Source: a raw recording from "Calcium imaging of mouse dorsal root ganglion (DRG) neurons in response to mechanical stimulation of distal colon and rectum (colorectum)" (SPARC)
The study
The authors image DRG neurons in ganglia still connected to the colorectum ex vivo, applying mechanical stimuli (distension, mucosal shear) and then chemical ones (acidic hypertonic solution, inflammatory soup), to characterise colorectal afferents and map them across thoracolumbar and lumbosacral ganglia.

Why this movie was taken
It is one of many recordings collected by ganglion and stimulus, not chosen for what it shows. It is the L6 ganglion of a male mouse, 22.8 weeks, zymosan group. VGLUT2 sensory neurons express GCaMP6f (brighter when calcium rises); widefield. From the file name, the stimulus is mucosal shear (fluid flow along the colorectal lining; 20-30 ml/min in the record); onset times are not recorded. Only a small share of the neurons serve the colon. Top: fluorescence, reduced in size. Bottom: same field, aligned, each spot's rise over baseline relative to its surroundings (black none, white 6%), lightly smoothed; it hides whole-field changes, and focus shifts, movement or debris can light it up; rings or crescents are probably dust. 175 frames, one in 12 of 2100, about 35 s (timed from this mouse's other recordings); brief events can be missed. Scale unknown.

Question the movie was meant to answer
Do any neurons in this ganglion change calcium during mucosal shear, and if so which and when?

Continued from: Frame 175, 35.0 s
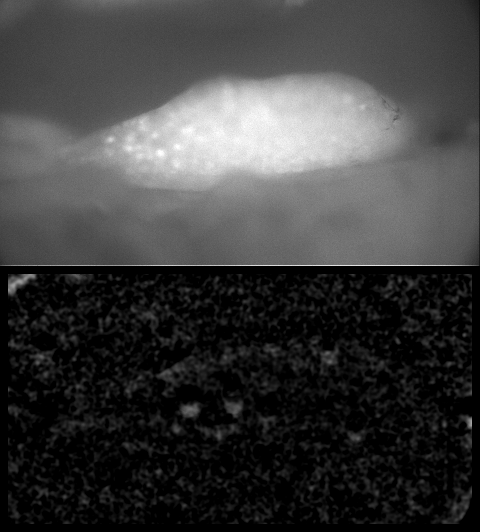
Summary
This ganglion holds somata of sensory neurons, a minority of which serve the colorectum. Shear can open mechanically gated channels in colorectal endings. Spikes that reach the soma admit calcium through voltage-gated channels, brightening GCaMP6f until pumps, exchangers and buffering clear it.

The ganglion starts quiet. One neuron at the middle-facing edge of the bright soma cluster loads calcium in two steps from about 2.4 s, reaches about 10% at 5.0–5.6 s and is largely clear by 7.8 s, probably after a spike train. A weaker neuron near the opposite end rises from about 4.6–5.0 s, holds about 4% to 14 s and is lost by about 19.3 s. A neuron on the upper margin climbs within about 0.6 s of the jerk at 5.8 s, holds about 6% to 12 s, and carries a weaker signal from about 20 to 28.5 s. A far-end neuron rises at 6.6–8.0 s and again at 20.3–20.7 and 21.7–24.3 s. A second margin cell, toward the far end, gives short rises at 17.9 and 29.8 s, and a soma-cluster cell one at 20.9 s.

The tissue is jerked at 5.6–5.8 s, mostly returns at 8.4 s, drifts out again until 24 s and steps back by 28.0 s, without broad recruitment. It ends close to rest.

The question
Partly. Yes, a few neurons change calcium during the recording. The first neuron is the surest, holding its place in the tissue through the jerk. The far-end neuron is convincing, because its first rise comes while the tissue lies still and it repeats at the same spot. The second candidate and the margin neuron are moderately convincing, both surviving the tissue's return at 8.4 s; the second margin cell also, as it rises twice. The soma-cluster event is small and single, and the mid-ganglion, inner-margin and lower-margin spots remain doubtful. Most somata show no detectable response, although deep cells and brief events could be missed. The movie does not show whether shear caused any of this: flow onset is unrecorded, colorectal neurons are not identified, and spontaneous firing is not excluded. In other work mucosal afferents are usually silent at rest and answer stroking with a brief burst (PMC6288476), which suits the short rises better than the plateaus lasting several seconds.

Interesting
1. Calcium time courses differ. The first neuron falls by half in about 1.5 s and the far-end neuron clears in under two, whereas the second candidate steps down and takes about five seconds. Single-spike signals recover in 1–2 s in this kind of preparation (PMC6513768), so the long plateaus probably need repeated spikes. Confidence is moderate for the difference, low for its cause. Repeated timed shear with single-unit recording would test it.

2. The margin neuron's rise begins at or just after the jerk. At the matching spot in another shear recording of this ganglion, a rise follows both large outward tissue shifts within about a second; in a probable distension recording it is bright before any large shift and dark through the largest one. It is therefore not simply a movement artefact, and may be excited by the pull, by the stimulus that moved the tissue, or neither. Confidence is low. Moving the ganglion without flow, and logging flow onset, would separate these.

3. The brightest somata are mostly not the ones that change. Resting brightness may reflect reporter level or focus more than excitability. Confidence is moderate here. Retrograde colonic labelling, baseline imaging without flow and a final depolarising stimulus would show which cells are colonic, spontaneously active or simply unresponsive.

